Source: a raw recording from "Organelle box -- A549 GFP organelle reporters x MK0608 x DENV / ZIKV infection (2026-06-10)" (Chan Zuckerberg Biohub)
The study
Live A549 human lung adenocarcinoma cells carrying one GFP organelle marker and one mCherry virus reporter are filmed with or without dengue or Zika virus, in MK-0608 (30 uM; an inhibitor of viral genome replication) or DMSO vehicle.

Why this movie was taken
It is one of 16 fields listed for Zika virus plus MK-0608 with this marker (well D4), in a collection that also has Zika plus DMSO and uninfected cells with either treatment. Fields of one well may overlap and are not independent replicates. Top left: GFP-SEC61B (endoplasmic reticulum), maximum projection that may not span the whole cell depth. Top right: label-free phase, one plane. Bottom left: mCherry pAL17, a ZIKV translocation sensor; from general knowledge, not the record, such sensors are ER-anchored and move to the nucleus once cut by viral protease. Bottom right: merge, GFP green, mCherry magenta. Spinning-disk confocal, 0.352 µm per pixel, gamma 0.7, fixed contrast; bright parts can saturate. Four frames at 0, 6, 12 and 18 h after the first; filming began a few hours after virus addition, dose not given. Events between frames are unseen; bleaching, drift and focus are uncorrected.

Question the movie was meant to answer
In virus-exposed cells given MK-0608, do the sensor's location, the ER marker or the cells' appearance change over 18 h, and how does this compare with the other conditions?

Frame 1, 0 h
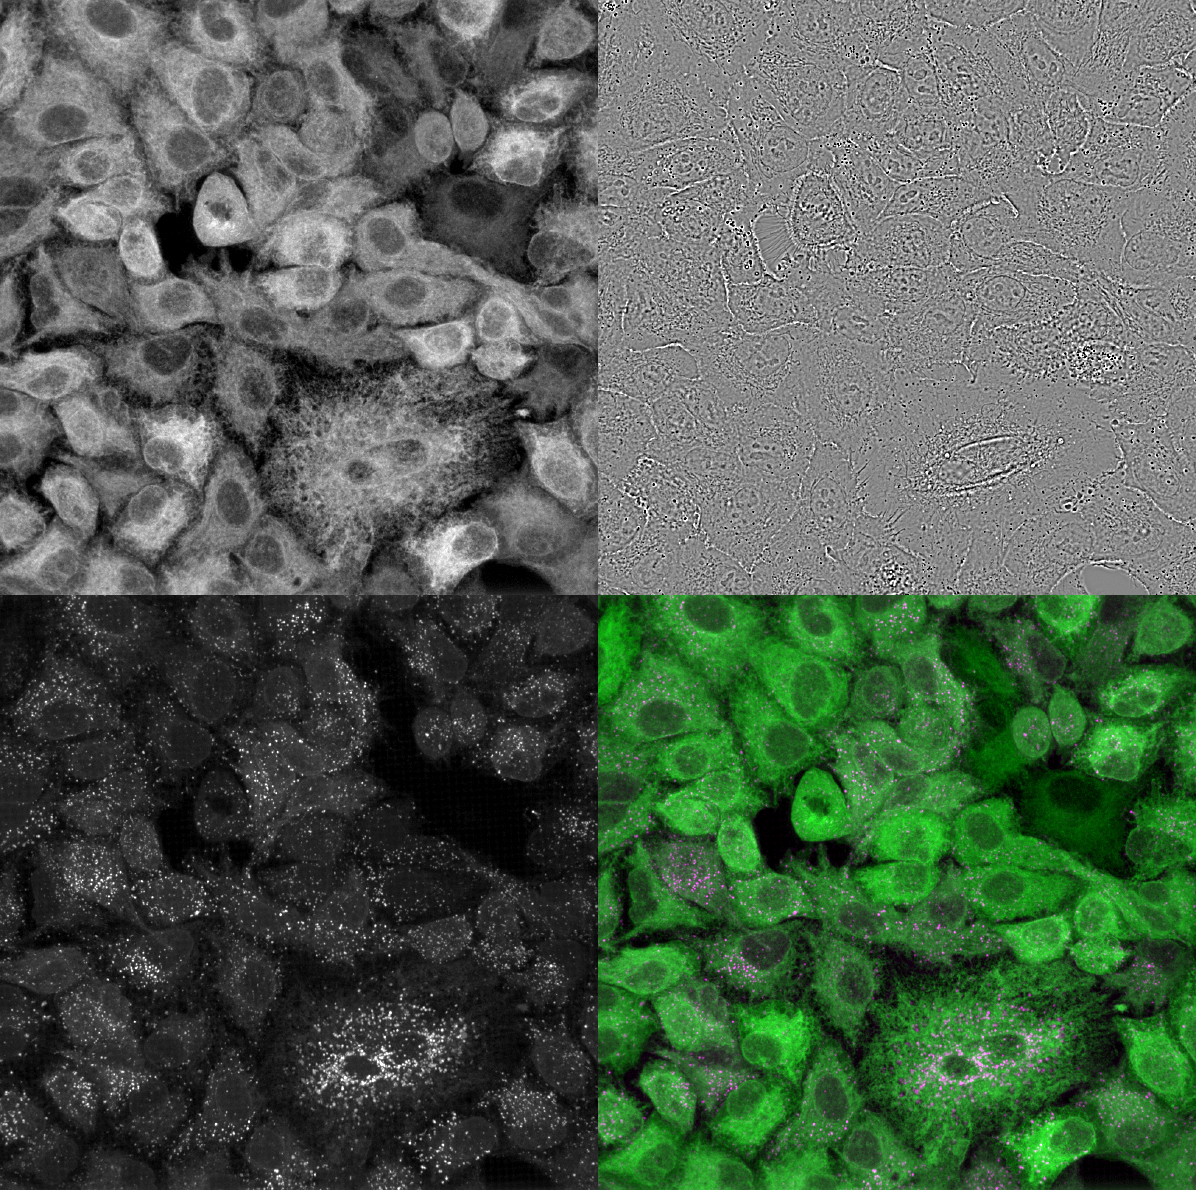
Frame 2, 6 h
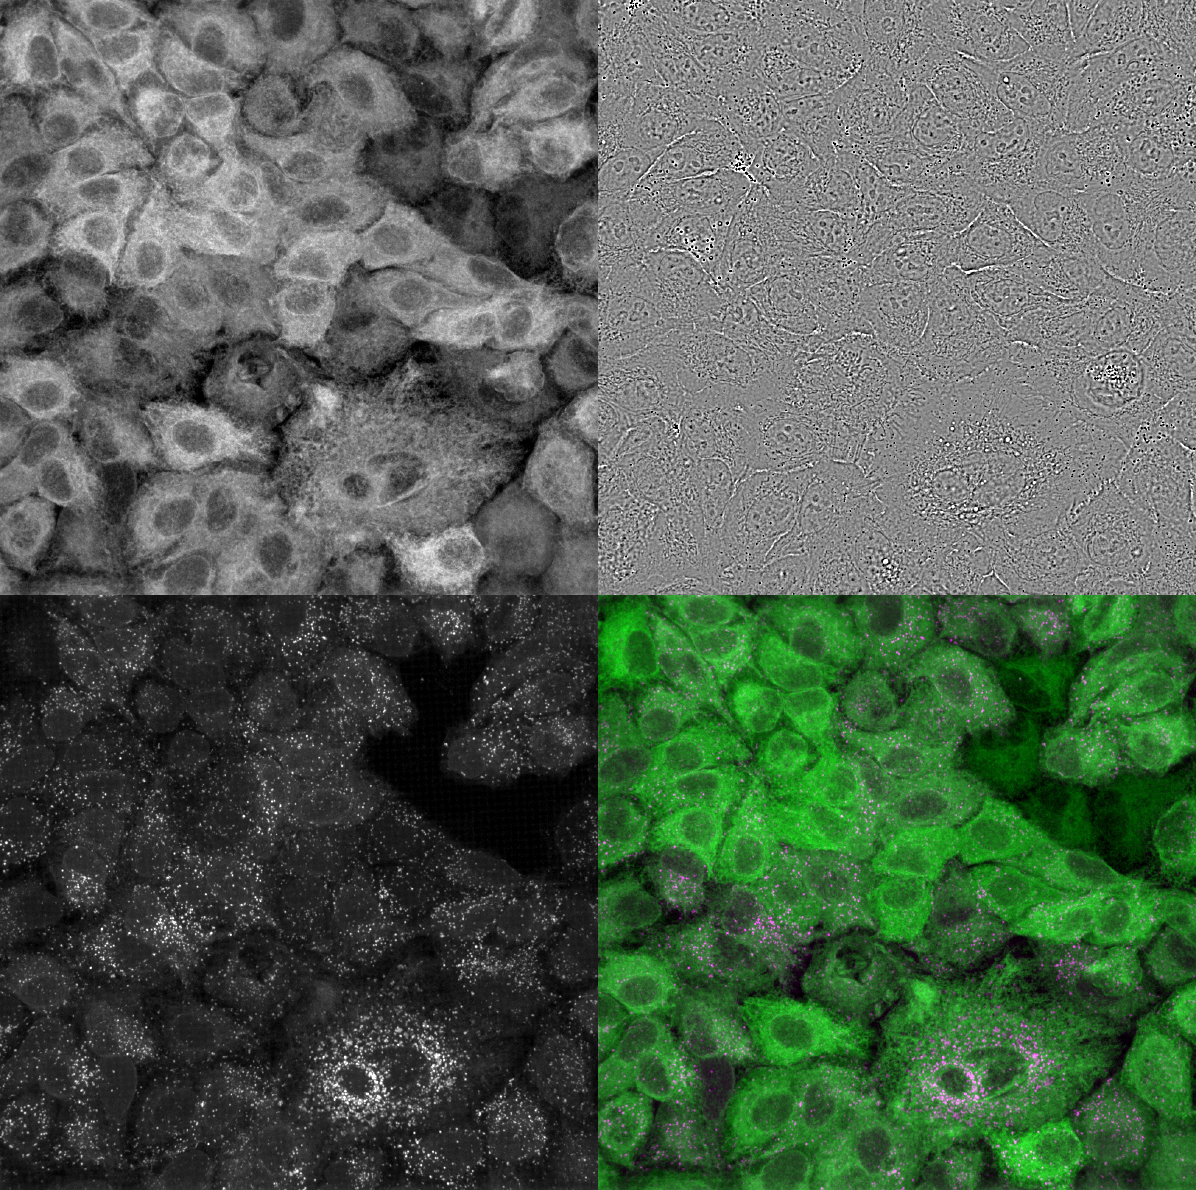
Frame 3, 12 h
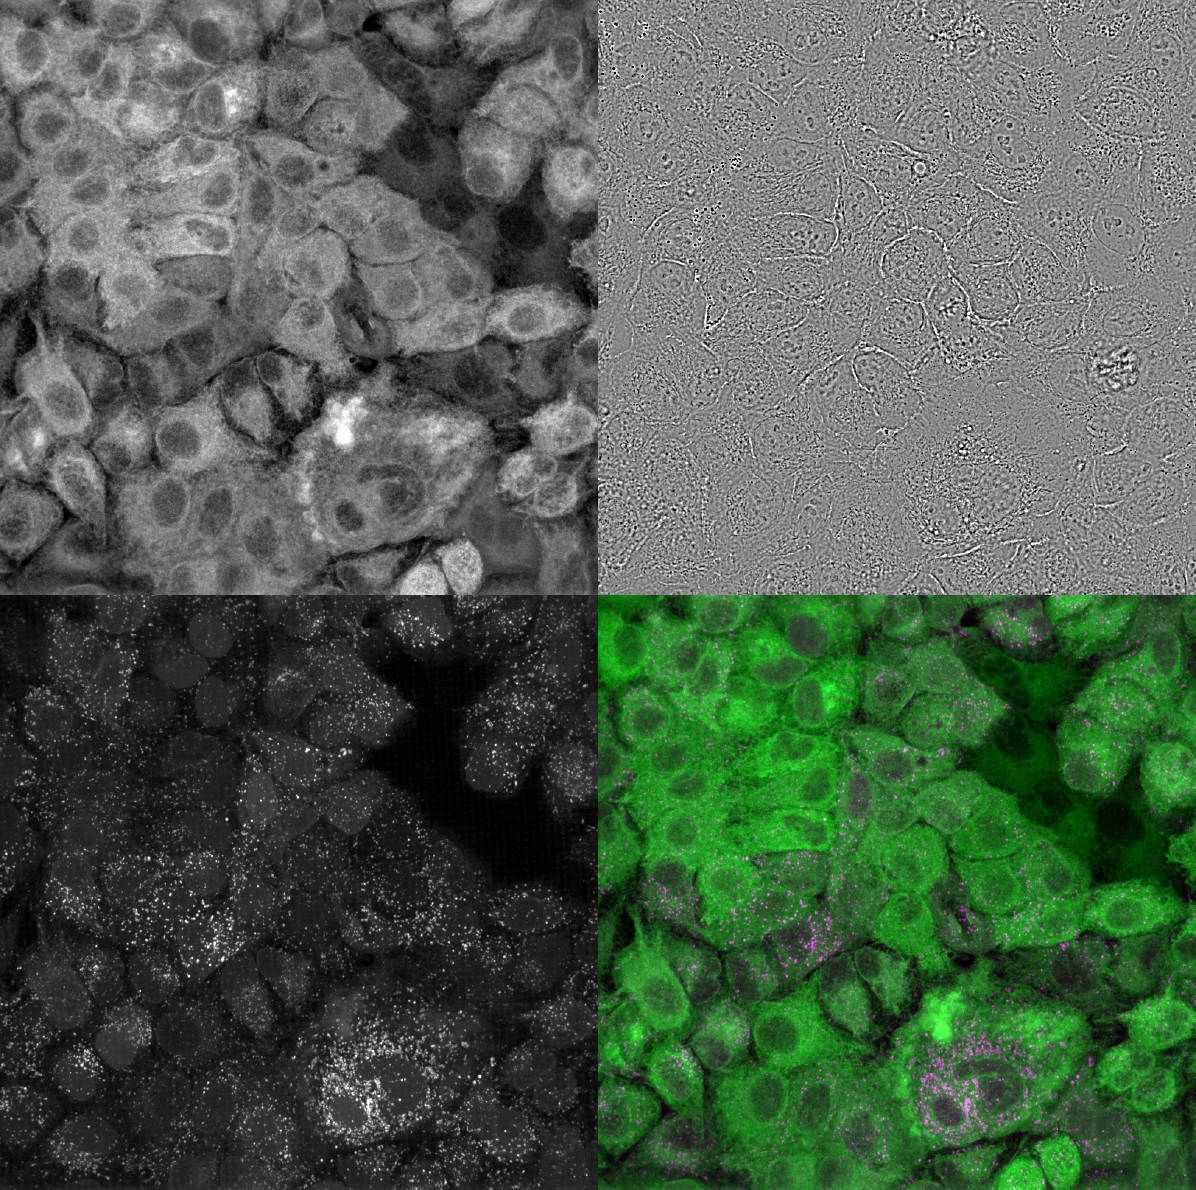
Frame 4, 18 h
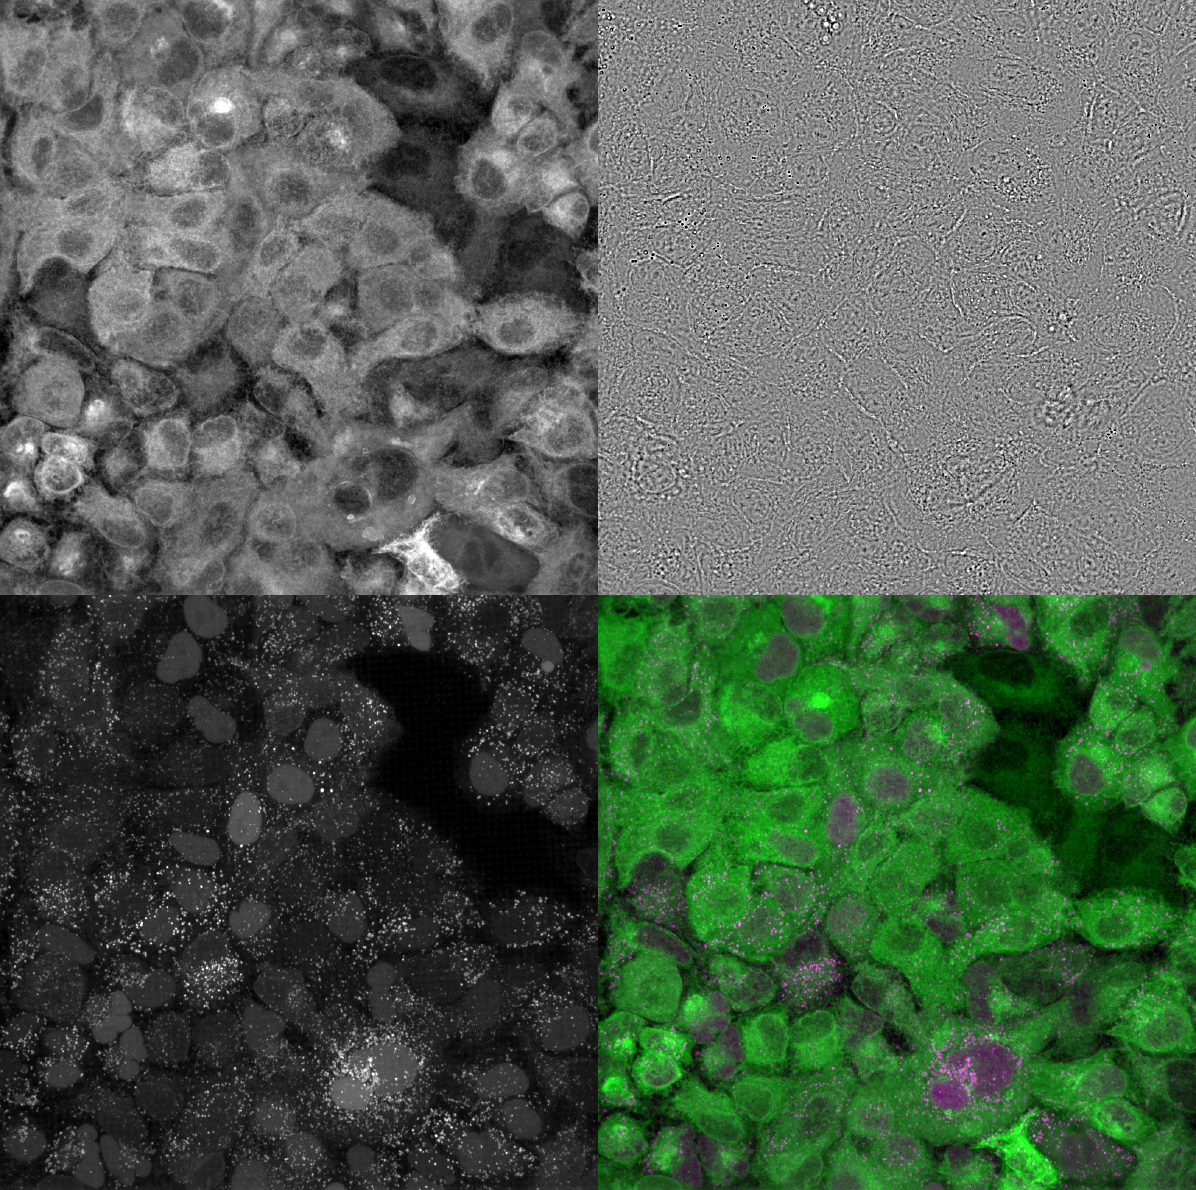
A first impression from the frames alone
ZIKV sensor enters nuclei late despite MK-0608. Sensor mCherry is absent from nuclei at 0 and 6 h, faintly raised in a few at 12 h, and smoothly fills at least 13 nuclei at 18 h. From the notes, uninfected fields show no comparable filling, and Zika plus DMSO fields fill earlier and in more cells. Some viral protease therefore probably accumulates under a replication inhibitor. The cause is open: incomplete block, slow phosphorylation or depletion of the nucleoside, or translation of incoming RNA alone. The late rise between 12 and 18 h fits slow residual replication better than a single early burst of translation, though slow sensor cleavage could also give a late rise.

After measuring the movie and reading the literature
Zika infection sensor fires late despite antiviral drug
In one well given Zika virus and the replication blocker MK-0608, about a third of the nuclei measured had filled with a viral-protease sensor at 18 hours, later and more dimly than in an untreated infected well, while none had in two uninfected fields; this may mean the drug slowed the infection without stopping it.

What cannot be tested comes first: there is one well per condition and no viral RNA, dose series, input control, polymerase-dead virus or protease inhibitor. The nuclear filling is seen; its cause is inferred.

The sensor does enter nuclei. In Zika-exposed A549 cells given MK-0608, mCherry begins as puncta and haze, with nuclei slightly dimmer than cytoplasm, as in uninfected cells. Using nuclei found without the mCherry channel, those with nucleus/cytoplasm above 1.5 went 0/52, 1/67, 4/58, 20/65 over the four frames in three fields of the well. Two uninfected fields gave 0/41, 0/48, 0/49, 0/57, and the order held for cut-offs of 1.2-1.8. A separate detector counted 36, 48 and 29 filled bodies at 18 h in the three MK fields. Most sampled nuclei, 45 of 65, did not pass the cut-off.

Virus with DMSO filled nuclei earlier and brighter: 2/23, 8/14 and 11/20 at 6, 12 and 18 h, with median nuclear signal 167 against 71 at 18 h. The drug well thus lags by 6-12 h, but unequal virus input between the two wells could contribute.

An imaging artefact is unlikely. The GFP is a maximum projection; the mCherry projection is unstated. Projection can lay cytoplasm over a nucleus, but should not make a smooth nucleus brighter than its surround, and would affect uninfected cells equally. Total mCherry in the main field is flat, background stays near zero, drift is small and no frame repeats. Four 6-hourly frames hide exact onset.

I favour incomplete inhibition (about 0.65). Published Vero EC50 values run from 1.3 uM (plaque) to 20 uM (cytopathic effect), so 30 uM may leak, although antigen was almost completely blocked at 11 uM there. At 18 h, sensor-positive nuclei in the MK fields had brighter juxtanuclear SEC61B peaks than negative ones (2.11 vs 1.46, 24 vs 41 nuclei, p=0.0001), significant in two of three fields; the continuous correlation is weak, and foci counts failed to separate conditions. Translation of incoming genomes alone remains open (about 0.2), since it is detectable early by luciferase and nonstructural proteins can remodel ER without replication (abstract).

The record has no paper. The nearest paper opened, PMC4862633, shows this drug weakly inhibiting Zika in bulk assays; the analogous ER-anchored sensor is in PMC9640912. What remains new is live per-cell timing under this drug. Mainly this is a caution: this MK-0608 well should not be presumed replication-free late in filming.

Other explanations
1. Translation of incoming genomes alone, with slow accumulation of cleaved sensor (about 0.2). For: early translation of incoming dengue RNA detectable by luciferase at 2 h; modest replication-independent signal from a yellow fever entry reporter; replication compartments can form from nonstructural proteins without RNA replication (abstract), so the ER link does not exclude it. Against: steep rise, 4/58 to 20/65 between 12 and 18 h; but slow cleavage and accumulation could mimic this, and four frames cannot decide.
2. Drug added late, depleted, poorly phosphorylated, or resistant virus. These are mostly sub-causes of incomplete inhibition and not separable here. Complete failure of activation is unlikely because MK-0608 is active against dengue in A549; resistance within the movie is unlikely (inference).
3. Different virus input, cell density or timing in well D4 than C4, with little drug effect (about 0.12). It explains the lag, not the filling, and is untestable with one well each.
4. Drug toxicity, stress or nuclear leak (<0.03): uninfected+MK field shows 0 of 83 nuclei over four frames.
5. Imaging artefact (<0.02): see full report.

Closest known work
Nearest: PMC4862633 (opened by passages). Same drug and virus; dose-dependent, rather weak inhibition in Vero, RNA onset 10-12 h. Differs: bulk or fixed assays, no live protease sensor, no A549.
PMC9640912 (opened by passages): ER-anchored NLS reporter freed by flavivirus protease enters nuclei from about 8 h after dengue infection, with ER signal increase. Differs: dengue, no MK-0608 in passages read.
PMC12928577 (opened by passages): MK-0608 active against dengue in A549 at 24 h, fixed antigen.
PMC4937216 (opened by passages): early translation of incoming dengue RNA; no MK-0608 passage found.
PMC7157815 (opened by passages): replication-independent yellow fever entry reporter.
PMC12713146 (opened by passages): live Zika-Venus imaging; no nucleoside or translocation sensor in passages read.
PMC10754076, PMC6714791 (not opened; abstract openings): perinuclear ER concentration driven by nonstructural proteins; compartments without RNA replication.
Left as new: only the live per-cell timing of this sensor under this drug.

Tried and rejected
- GFP-foci counts: uninformative (uninfected+MK had 160 at 0 h, more than any infected field).
- Foci-to-positive-nucleus distance: p=0.07 main, 0.0005 D4_10, <0.001 D4_7; weak because foci lie beside any nucleus. Replaced by the positive-versus-negative nucleus comparison, which gave significance in main and D4_7 but not D4_10; the two tests disagree on main and D4_10.
- Exact 6 h lag: suggested by body counts, not by nuclear ratios, so widened to 6-12 h.
- GFP-hole segmentation misses many lobed nuclei; the body detector can cut or miss nuclei (overlays).
- One MK nucleus already passed 1.5 at 6 h (1/67, D4_10).
- C4_4 and other listed movies were not opened (five-movie limit). A folder other10 appeared in the sandbox without my opening it and was left unread.

